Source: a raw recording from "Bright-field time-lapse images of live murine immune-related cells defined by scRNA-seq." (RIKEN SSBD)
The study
Single live mouse cells were filmed without labels, then isolated by an automated cell picker and profiled by single-cell RNA sequencing, which assigned each cell's type. One set covers three cell lines (T cell, leukemia, hematopoietic progenitor); the other, which includes this movie, covers primary peripheral blood mononuclear cells (CD4+ T, CD8+ T and B cells).

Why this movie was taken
It is one of many similar recordings, apparently collected to pair a cell's bright-field appearance and behaviour with its sequencing-defined type (purpose inferred). This cell was typed as a B cell. No treatment, stimulus or control is recorded; medium, temperature and substrate are unknown. Imaging was greyscale transmitted light on a Nikon Ti2-E inverted microscope, 20x objective, one focal plane. Brightness is optical contrast and depends on focus; there is no reporter. There are 30 frames, 1 min apart, 0 to 29 min. The single panel is a 32 x 32 µm crop, enlarged 4x (0.08 µm per pixel as shown; original 0.32 µm) with fixed contrast and no frames dropped or averaged. The crop appears re-centred on the cell in each frame (inferred), so travel across the dish cannot be read. It was not chosen for any event.

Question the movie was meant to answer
What do the outline, size, internal texture and optical contrast of this cell look like over 29 min, and do any of them change?

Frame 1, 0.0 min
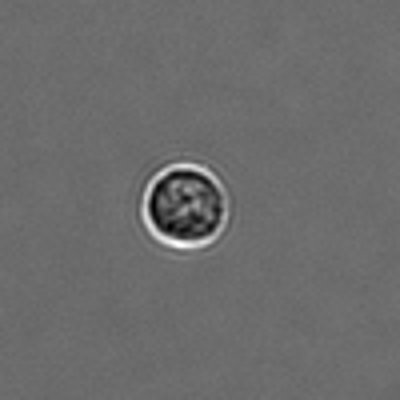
This is a single primary mouse B cell, identified afterwards by its RNA. A resting circulating B cell is mostly nucleus: a compact, heterochromatin-rich nucleus fills most of the volume, and a thin shell of cytoplasm holds a few mitochondria and a small secretory system. Beneath the plasma membrane, an actin cortex with myosin and ERM linkers sets surface tension. In other work, unstimulated lymphocytes in suspension stay round with short microvilli, which are too fine to resolve here. Chemokine or integrin signals break that symmetry into a leading edge and a uropod, while antigen on a surface makes B cells spread. The recording asks whether this cell's shape, size and texture hold steady for half an hour with no recorded stimulus.

At the start the cell is unpolarised. Its outline is almost circular and about 6-7 µm across, the size of a small, resting lymphocyte rather than an enlarged blast, and it shows no lamellipodium, uropod or bleb. The smooth, sharply refracting edge suggests an intact membrane around dense contents and a cortex under even tension. The mottled interior probably combines chromatin clumps with overlying organelles, which one unlabelled focal plane cannot separate. A single frame cannot show whether the cell is quiescent or only momentarily round.

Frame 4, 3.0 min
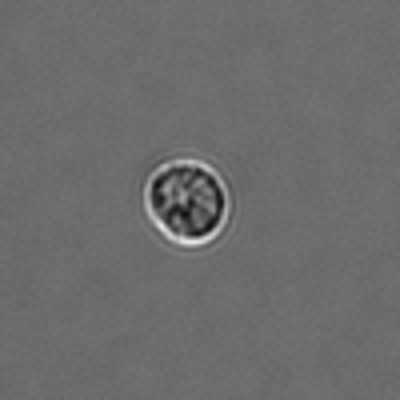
The cell keeps its size and stays unpolarised, but it is not static: its surface gives way slightly in places while its contents present a new pattern every minute. At 1 min a small break interrupts the refracting rim on one side, and by 2 min the rim is whole again. At 3 min a different stretch of the edge is flattened, making the outline slightly oval. Such shallow, short-lived changes could come from local variation in actomyosin tension, or from an already uneven cell turning a different profile toward the lens. No lamellipodium or uropod forms.

The dark and light patches cannot be matched from one minute to the next. In other interphase cells, chromatin domains usually shift only a fraction of a micrometre over minutes, so chromatin movement alone is unlikely to explain this. Rolling of a loosely attached cell, rotation of its nucleus or moving organelles would fit better; a small focus drift could add to it.

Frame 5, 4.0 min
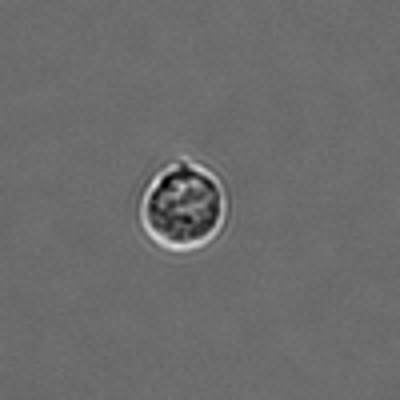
The B cell breaks its round symmetry at one point: a small nipple-like protrusion, somewhat under 1 µm wide and long, now projects from its edge. Dark material continuous with the cell interior fills its base and interrupts the refracting rim, with a faint bright cap beyond, so this looks like an extension of the cell rather than attached debris. The flanks beside it straighten into a slight teardrop, while the stretch flattened at 3 min is round again.

Actin polymerisation could push out such a tip, or pressure could drive a small bleb through a locally weakened cortex. The tapered flanks would also fit a tether or an early uropod, but one frame cannot choose between them. Rolling could instead have brought an existing projection into profile; the rim break at 1 min may have been the same structure. The dark zone beneath the tip may be cytoplasm gathered beside an off-centre nucleus. The cell body keeps its size, so nothing suggests swelling or spreading.

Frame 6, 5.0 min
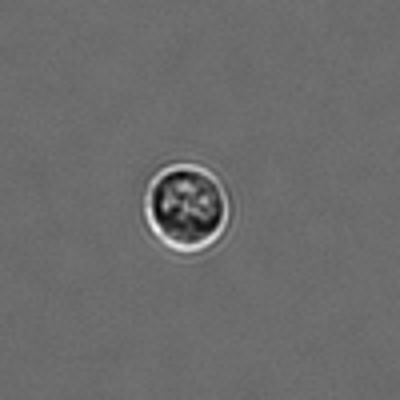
The B cell is again without a visible protrusion: within a minute the nipple has gone from the profile, and an unbroken refracting rim runs where its dark base had interrupted it. The straightened flanks have rounded too, leaving a smooth, very slightly oval outline of nearly the same size, so the membrane has either resealed its contour under even cortical tension or turned a different side to the lens.

In other cells, small blebs are drawn back by reassembled, myosin-contracted cortex in about 1-2 min (PMC4632591), which would fit. A committed uropod usually lasts longer, so that reading is weakened. Rolling remains at least as likely: the fine interior pattern is also new, and the projection could simply lie above or below the focal plane. The broad dark zone opposite the former tip is weaker evidence, because that side of the interior has been the darker one, and the rim beside it the brighter one, since the start; lopsided lighting probably contributes. A return of the same structure would favour rolling, though repeated blebbing at a weak spot could look alike.

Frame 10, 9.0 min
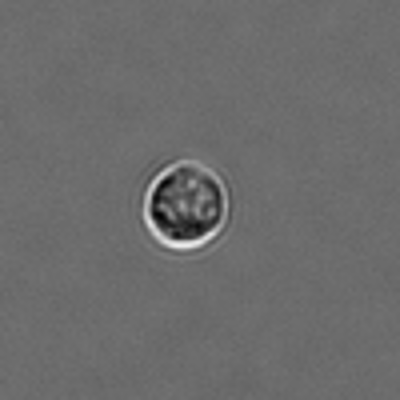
The B cell's surface yields again, this time as a low, blunt bulge about 2-3 µm wide. The sequence is uneven: at 6 min the rim has a slight irregularity, at 7 min a notch in the same sector, by 8 min it is smooth and round, and at 9 min the bulge appears between straightened flanks. The bulge is on roughly the side where the nipple stood at 4 min, but it is broader, has pale contents and keeps a continuous, though fainter, rim.

Recurrence in one sector could mean a locally weaker or more active patch of cortex, where pressure or actin growth pushes the membrane out. It is not strong evidence, though: this half of the rim has been the fainter half throughout, and the interior opposite has been the darker side since the start while fine texture kept changing. A shading that stays put while the contents change is probably lopsided lighting, which makes small gaps easier to see on the dim side. The bulge itself is a real change of contour, but free rolling cannot be ruled out from where it appears. Size is steady, with no sign of spreading or sustained polarity.

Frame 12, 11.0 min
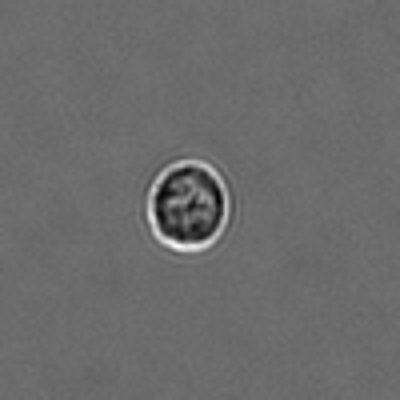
The B cell draws in its blunt bulge and becomes more oval without a clear change in size. By 10 min the former bulge has flattened and the outline is already slightly elongated, while a shallower, faint-rimmed fullness with a small kink beside it appears about a quarter-turn around the edge. By 11 min that too has gone: the cell is a smooth oval, roughly 6.4 by 7.5 µm, with a slight dent near one end. Projected area is only a few per cent larger than a minute before, within the scatter between frames, which argues against swelling or spreading.

The shift in site weakens my idea of one fixed weak patch; cortical tension may instead relax and recover at different places. Rolling could do the same by turning different parts of an uneven surface into profile, and the dark zone that stays put at 10 min does not exclude it, because that shading has kept its direction since the start. By 11 min the lopsidedness is weaker, without changing direction, and pale, branching texture fills a more even dark border; tilting, internal rearrangement or a focus shift could each contribute. The oval is not yet polarity: neither end forms a front or uropod.

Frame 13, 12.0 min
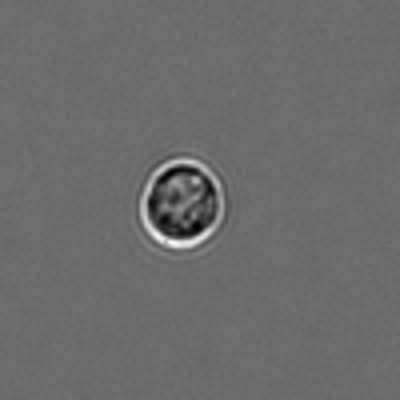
The B cell relaxes part of the way back toward round. Its long axis shortens slightly and its width grows to about 6.8 by 7.4 µm, and the dent near one end fills out, leaving only a pinpoint break in the rim at about the same place. A cortex regaining even tension would do this, although so small a change could also come from slight tilting. The projected area stays about the same, and no front or uropod develops, so the oval has not led to polarity.

The interior changes less completely than in earlier minutes: a pale diagonal band with a dark patch beside it resembles part of the 11 min texture, slightly displaced. If these are the same structures, the contents shifted modestly rather than turning over. A compact bright spot, roughly half a micrometre wide, is newly conspicuous near the edge. It could be a vesicle or lipid droplet entering focus, or simply a gap between denser structures; one frame cannot identify it.

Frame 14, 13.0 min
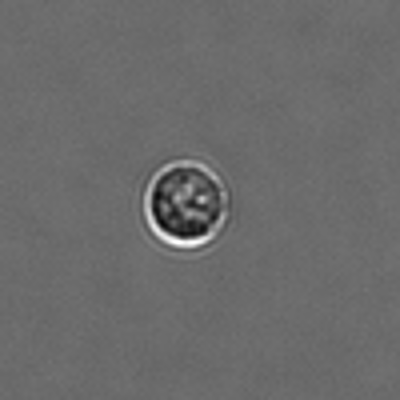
The B cell continues rounding up, but one side of its edge yields again. The outline is now about 6.7 by 7.1 µm, with projected area much the same, and the former pinpoint rim break has closed. About a quarter-turn or more away, the rim has become thin and uneven over roughly 2-3 µm, with pale material beneath it and a small step at one end. A shallow bleb or local cortical loosening would fit, as would an irregular surface tilted partly out of focus. The closing of one defect as another appears supports shifting weak sites rather than one fixed patch.

A compact bright spot lies about 1.4 µm from its 12 min position, deeper inside. If it is the same structure, a vesicle or droplet becomes likelier than a chance gap. A pale band also seems turned in the same direction, so the nucleus or whole cell may have rotated, but their spacing changed and the match is tentative. No stable front or uropod forms.

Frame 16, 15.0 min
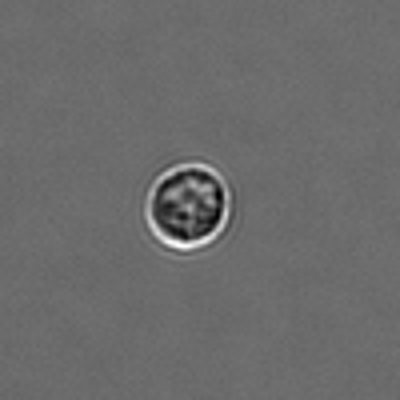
The B cell restores a continuous edge, and its brief surface defects again fail to grow into a front or tail. By 14 min the thin, uneven rim seen at 13 min has recovered, while a small break appears almost opposite it and a short stretch of edge flattens elsewhere. By 15 min both have gone, leaving a smooth, slightly oval cell with a faintly angular end and nearly unchanged projected area. Small, local changes in actomyosin tension or membrane-cortex attachment would fit, although tilting could bring different parts of an uneven surface into profile.

The compact bright spot cannot be followed past 13 min, which weakens the case for a persistent vesicle or droplet, though it may have left focus. A dark patch against the edge at 14 min may have shifted about 1 µm along it by 15 min, consistent with modest rotation. The remaining texture does not turn with it clearly, so tilt or internal rearrangement probably contributes.

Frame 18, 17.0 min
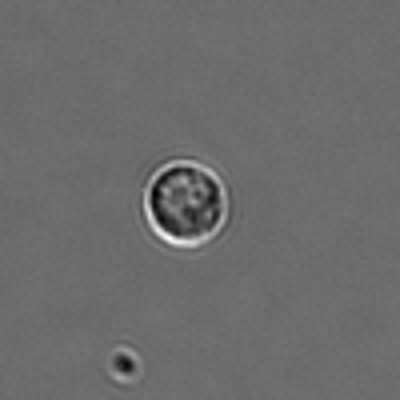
The B cell holds its rounded shape while its contents keep rearranging. Its slight oval at 15 min is less marked by 16 min, and at 17 min it still measures about 6.7 by 7.1 µm. The rim stays closed, with only slight thinning on one side beside a pale spot. This suggests the cortex is under nearly even tension, with no swelling, spreading or front-and-tail polarity.

The coarse pale patches give way to finer mottling at 16 min and return in a new arrangement at 17 min. A dark patch stays near the same edge throughout; if it is one structure, free tumbling becomes less likely, and organelle movement, nuclear turning or a small tilt would fit better.

A compact body about 1.5-2 µm across appears some 14 µm from the cell's centre at 17 min. It could be a platelet or cell fragment, and probably drifted into view. No bud or loss of cell size links it to the B cell, and no contact or response is visible.

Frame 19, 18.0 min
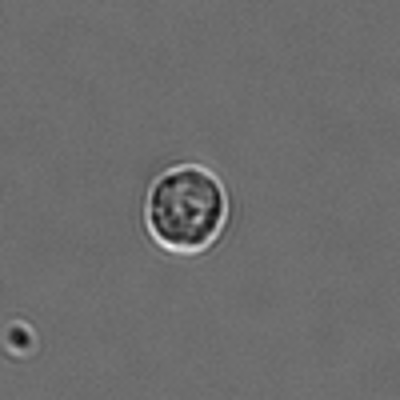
The B cell becomes slightly angular without gaining area: a flank on one side straightens, leaving a blunt corner at one end, and the opposite flank flattens too. It now measures about 6.7 by 7.2 µm. The rim stays closed and contents still lie beneath the corner, so this is a gentle contour change, from uneven cortical tension or a tilted irregular surface, rather than a bleb or leading edge.

A central dark patch may persist about 0.6 µm away, while the pale spot beside last minute's thin rim may have shifted inward; most other texture is new. The small body moves about 8-9 µm relative to the cell, to about 17 µm away, which confirms that it is separate. In water-like medium, thermal motion alone could carry a particle this size that far, though flow could too. An unattached cell could likewise turn some 40° per minute, so passive rotation deserves more weight than I gave it at 17 min.

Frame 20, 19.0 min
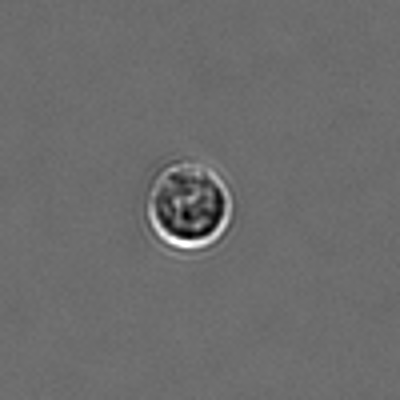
The B cell loses its blunt corner and becomes rounder, about 6.6 by 6.9 µm, but the edge there does not regain a clean boundary. Along roughly 3-4 µm the rim turns thin and patchy over pale, granular material, while the opposite rim brightens above a dark crescent. One possibility is a shallow bleb or a loosened cortex over a pocket of cytoplasm. A tilt that carries the former corner out of focus would fit equally well, and stronger fringes around the cell suggest that focus also changed. The bright rim and dark crescent lie on the side that has been favoured throughout, so lopsided lighting exaggerates the contrast and gives little reason to place the nucleus toward that side. Projected area falls slightly at most, so this is not swelling or spreading, and no lamellipodium or uropod appears.

The central dark patch may persist, displaced by nearly 1 µm, but the pale texture around it is rearranged, consistent with tilt or internal movement. The small body has left the crop without visible contact with the B cell.

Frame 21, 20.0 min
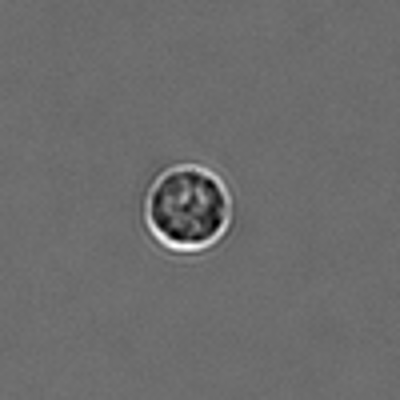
The B cell restores a closed edge within a minute, so the patchy sector at 19 min was another brief disturbance and not a growing bleb or lasting membrane damage. A continuous rim now crosses that sector, and the outline is about 6.8 by 7.1 µm, within the earlier range. Renewed membrane-cortex attachment would fit, but so would a small tilt that brings this edge back into focus. A faint pale gap beneath the rim about a quarter-turn away is too slight to call a new bulge.

The dark crescent has broken into separate clumps spread around most of the margin, with pale patches between them and toward the centre. This weakens my suggestion of a nucleus held to one side over a cytoplasmic pocket, since a real displacement would have had to reverse within a minute. The clumps could include heterochromatin at the nuclear margin, though organelles or optical overlap could look alike. A small central dark spot may be last minute's, about 0.7 µm away; the remaining texture cannot be matched, which again favours tilt or internal movement over simple in-plane turning.

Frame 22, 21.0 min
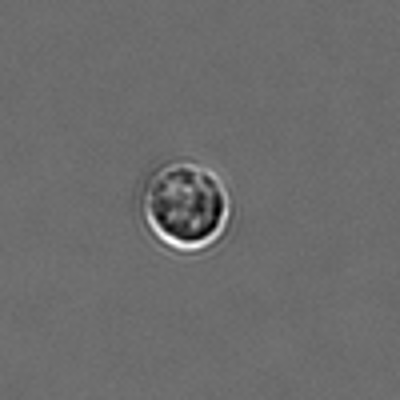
The B cell's surface is creased at one point, and a pale arc runs inward from the small notch there, about 1 µm inside the edge for roughly 3 µm, setting off a sliver of dark material. This could be a low lobe or membrane fold seen partly from above, or the nuclear margin with a crescent of cytoplasm outside it. A bleb that left its old cortex behind could look similar, but the edge beyond the arc does not bulge outward, so that fits less well.

On the side away from the arc, the rim has thinned over pale, granular contents, while a dark crescent lines the opposite margin. This resembles the 19 min arrangement, and it returns facing much the same way although the contents between have been rearranged. That points to lopsided lighting, made stronger by a focus shift or slight tilt, more than to repeated damage at one patch of membrane. The outline is slightly narrower, about 6.5 by 6.9 µm, but the faint rim makes shrinkage uncertain. No front or uropod forms.

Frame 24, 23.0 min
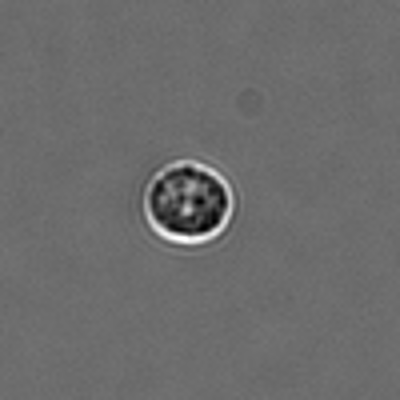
The B cell smooths out its crease and then becomes slightly peaked elsewhere. By 22 min the notch and the pale arc behind it have gone and a continuous rim surrounds the cell, so any fold or lobe was short-lived or has tilted out of view. At 23 min two neighbouring flanks straighten toward a low apex, where dark material presses into the inner edge of the rim. This recalls a milder form of the 4 min nipple, but the rim stays closed. Local actin-driven pushing, uneven cortical tension or an irregular surface turned into profile could each produce it.

The outline measures about 6.8 by 7.1 µm again, so the narrowing at 21 min was not lasting shrinkage. Small dark spots around a pale centre at 22 min give way to a bright central spot beside a dark one, with no secure match.

A faint, probably out-of-focus body is already in the surroundings at 22 min, about 17 µm from the cell's centre, and by 23 min it lies about 9-10 µm away, having moved some 11-12 µm relative to the cell. The cell makes no visible contact with it, and the apex does not point directly at it.

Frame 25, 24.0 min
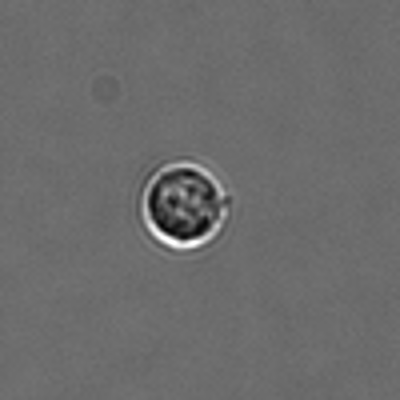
The B cell again carries a small projection, about 0.5 µm wide and reaching some 0.6 µm beyond the rim. The 23 min apex has rounded off, and the new tip sits about a quarter-turn from it. A grey neck joins the tip to the interior through a rim break, and the dark margin beneath opens into a pale gap about 2 µm wide. A tiny bleb or actin-supported tip beside an organelle-poor pocket could produce this. So could a lasting irregularity tilted into profile, or a particle stuck to the membrane.

The recurrence 20 min after the first nipple keeps a persistent structure plausible, but identity cannot be shown. In-plane turning of the 23 min apex fits poorly, because the interior spots do not turn with it. The cell remains about 6.8 by 7.0 µm, without swelling or a developed uropod. The faint body has moved about 11-12 µm relative to the cell, with no contact in either frame, and the tip does not point toward it.

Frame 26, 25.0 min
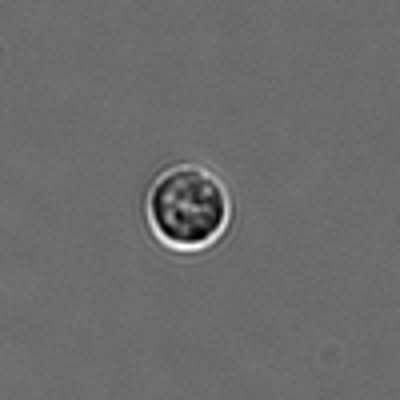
The B cell appears to have turned by roughly a sixth of a turn in the focal plane. Two dark spots, some of the pale patches and the pale gap beneath the 24 min tip reappear displaced in the same sense by about 60°, the dark spots keeping their spacing. The match is only partial, so some tilt or internal movement was added, but it is the clearest so far between consecutive minutes. It suggests an unattached or weakly held cell that rolls by thermal motion or flow. Turning of this kind could also explain the earlier changes of texture, though most of those match poorly at any in-plane angle and would need turning out of the plane.

The projection no longer extends beyond the edge, but a small bright notch interrupts the rim about where its base should have been carried, which supports the turn. The tip may have been retracted, leaving a crease, or a little tilt may have moved it out of profile. The cell stays near 6.7 by 7.0 µm, without a front or uropod. A faint body lies some 16 µm from its centre, without contact. If it is the one seen at 24 min, it moved about 27 µm relative to the cell, much farther than in earlier minutes, so either some flow acted or this is a different body.

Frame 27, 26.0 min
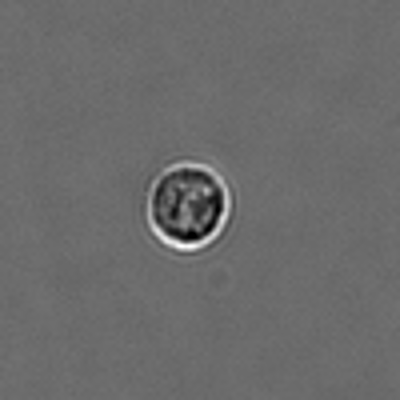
The B cell no longer shows the notch left at 25 min, and a continuous rim now crosses that stretch. A compact bright spot just inside it appears almost in place, within about 0.2 µm relative to the cell. If it is the same spot, large in-plane turning did not carry the notch away, and real smoothing of a membrane crease by cortical tension would be possible.

The rest of the interior does not support a cell that stayed still. As a whole, the texture has almost no resemblance to that of 25 min in place, yet it resembles it about as well as in the previous minute if the cell has turned roughly another 90° in the same sense. Two dark spots could instead have stayed on one side and joined into a bar, one shifted about 0.5 µm. So continued rolling, a tilt, and rearrangement around a fixed spot all remain open, and rolling could equally have taken the notch out of profile.

The outline, about 6.8 by 7.1 µm, has gently straightened lower flanks but no front or uropod. A faint body, perhaps the earlier one, lies about 6 µm from the cell's centre, without visible contact or response.

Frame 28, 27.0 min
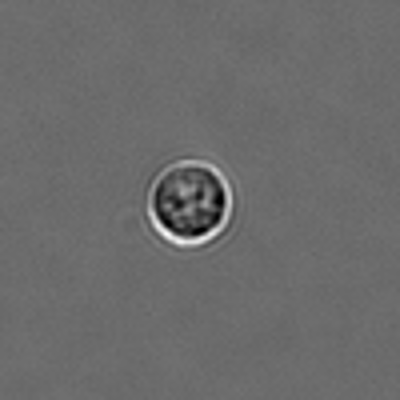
The B cell rounds up a little more and keeps its surface closed. Its outline is now about 6.8 by 7.0 µm, the lower flanks straightened at 26 min have mostly curved out again, and the rim is still continuous where the 25 min notch had been. The closed edge suggests an intact membrane under nearly even cortical tension, though its shape alone cannot show how active that cortex is.

The contents change more than the outline. The dark bar gives way to two separate dark spots, one on each side of a pale central patch. Simple in-plane turning about the cell centre would not carry both parts of the bar there, so tilting or internal movement is more likely. The compact bright spot is no longer distinct, so it cannot help decide whether the notch was smoothed out or rolled out of view.

A very faint body, if the same one, has moved about 8-9 µm relative to the cell. It lies some 5 µm from the centre, probably at another height, with no visible contact or response.

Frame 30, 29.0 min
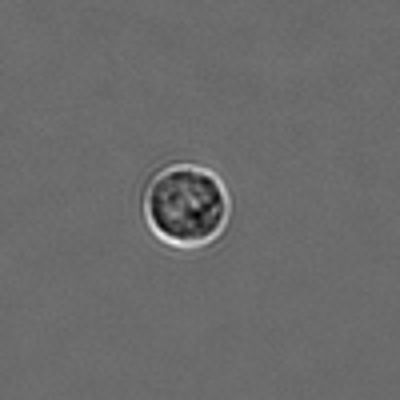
The B cell briefly becomes peaked once more, then ends the recording round. At 28 min one flank straightens toward a low apex where dark material presses into a thinned rim. A dark patch already lay against that margin at 27 min, and the interior as a whole matches the 27 min pattern fairly well after a turn of about 20°, in the sense that would carry this patch toward the apex. A small roll could therefore have brought a lasting irregularity into profile, though local pushing or cortical yielding there fits too. By 29 min the apex has gone and the rim is closed, with a slight kink about a quarter-turn away.

From 28 to 29 min the texture matches at no in-plane angle, so tilt or internal movement fits better than simple turning. The faint body moves off to about 11 µm, then leaves, without visible contact.

The final outline, about 6.8 by 7.0 µm, is close to that at the start. Over half an hour this cell shows brief surface irregularities and changing texture, but no sustained growth, spreading or polarity. That fits a resting B cell, without proving quiescence.

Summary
A circulating B cell is largely nucleus, wrapped in thin cytoplasm and an actomyosin cortex that resists internal pressure and keeps an unstimulated cell round. This cell stayed compact and unpolarised for 29 min, but its surface yielded briefly and often. A nipple-like projection appeared at 4 min and was gone from the profile by 5 min. A blunt bulge at 9 min had flattened by 10 min, the cell became oval at 11 min (about 6.4 by 7.5 µm), and it had rounded again by 13-14 min. Angular contours, patchy rims and a crease came and went between 18 and 23 min. A second small tip appeared at 24 min, and a low apex at 28 min was gone by 29 min. Local cortical yielding would fit, as would an uneven cell tilting in the focal plane. Internal texture changed almost every minute. One roughly 60° turn between 24 and 25 min, in which dark spots and the base of the tip moved together, was the clearest evidence that whole-cell rotation contributes.

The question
The movie answers the descriptive question clearly and the causal one only partly. The outline is nearly circular at 0 and 29 min, most oval at 11 min and almost as oval at 3 and 23 min, and slightly angular or peaked at 18, 23 and 28 min. Size is stable, usually about 6.7-6.8 by 7.0-7.2 µm; projected area varies by about 2% between frames and drifts by less than that over the whole recording, with no sustained swelling, shrinkage or spreading. The interior stays mottled, with dark and pale patches whose arrangement changes throughout. Rim contrast varies, being weaker at 18 min than at 0 or 23 min, but shows no lasting trend; focus could explain much of that. One side of the rim stays brighter, above a darker interior, in nearly the same direction throughout while the contents change. That is probably lopsided lighting, and since most rim gaps fall on the dimmer half, where they appear says little about weak patches of cortex. One focal plane cannot separate cortical activity from tilting, and one cell cannot define a B-cell appearance. A CD4+ T cell in a sister recording did elongate clearly within its half hour, so such a shape change would have been visible here.

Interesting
1. Small projections at 4 and 24 min each left the profile within a minute. They could be blebs, actin-supported tips or one persistent structure rolling through focus. I am confident they occurred, but not of their cause. Filming membrane and F-actin every few seconds in 3D, with and without blebbistatin or latrunculin, would help separate these.

2. The contents partly kept their pattern through a large turn at 24-25 min, and perhaps through further turns of about 90° at 25-26 min and 20° at 27-28 min, but matched no better than unrelated frames at most other times. Three sister cells, two B and one CD4+ T, match more often from one minute to the next. Irregular thermal tumbling, much of it out of the focal plane, probably explains much of the texture change, with moderate confidence; nuclear rotation or organelle movement may add to it. Labelling nucleus, mitochondria and surface together, and comparing live, fixed and gently tethered cells, would test this.

3. Small bodies passed nearby at 17-18 and 22-28 min without visible contact or response. They could be platelets, fragments or debris. Whether they are the same body is uncertain: between 24 and 25 min the faint one would have had to move about 27 µm relative to the cell, against 7-12 µm in other minutes. CD41, annexin V and DNA staining could identify them, and uncropped, multi-plane images could show their origin and true distance.

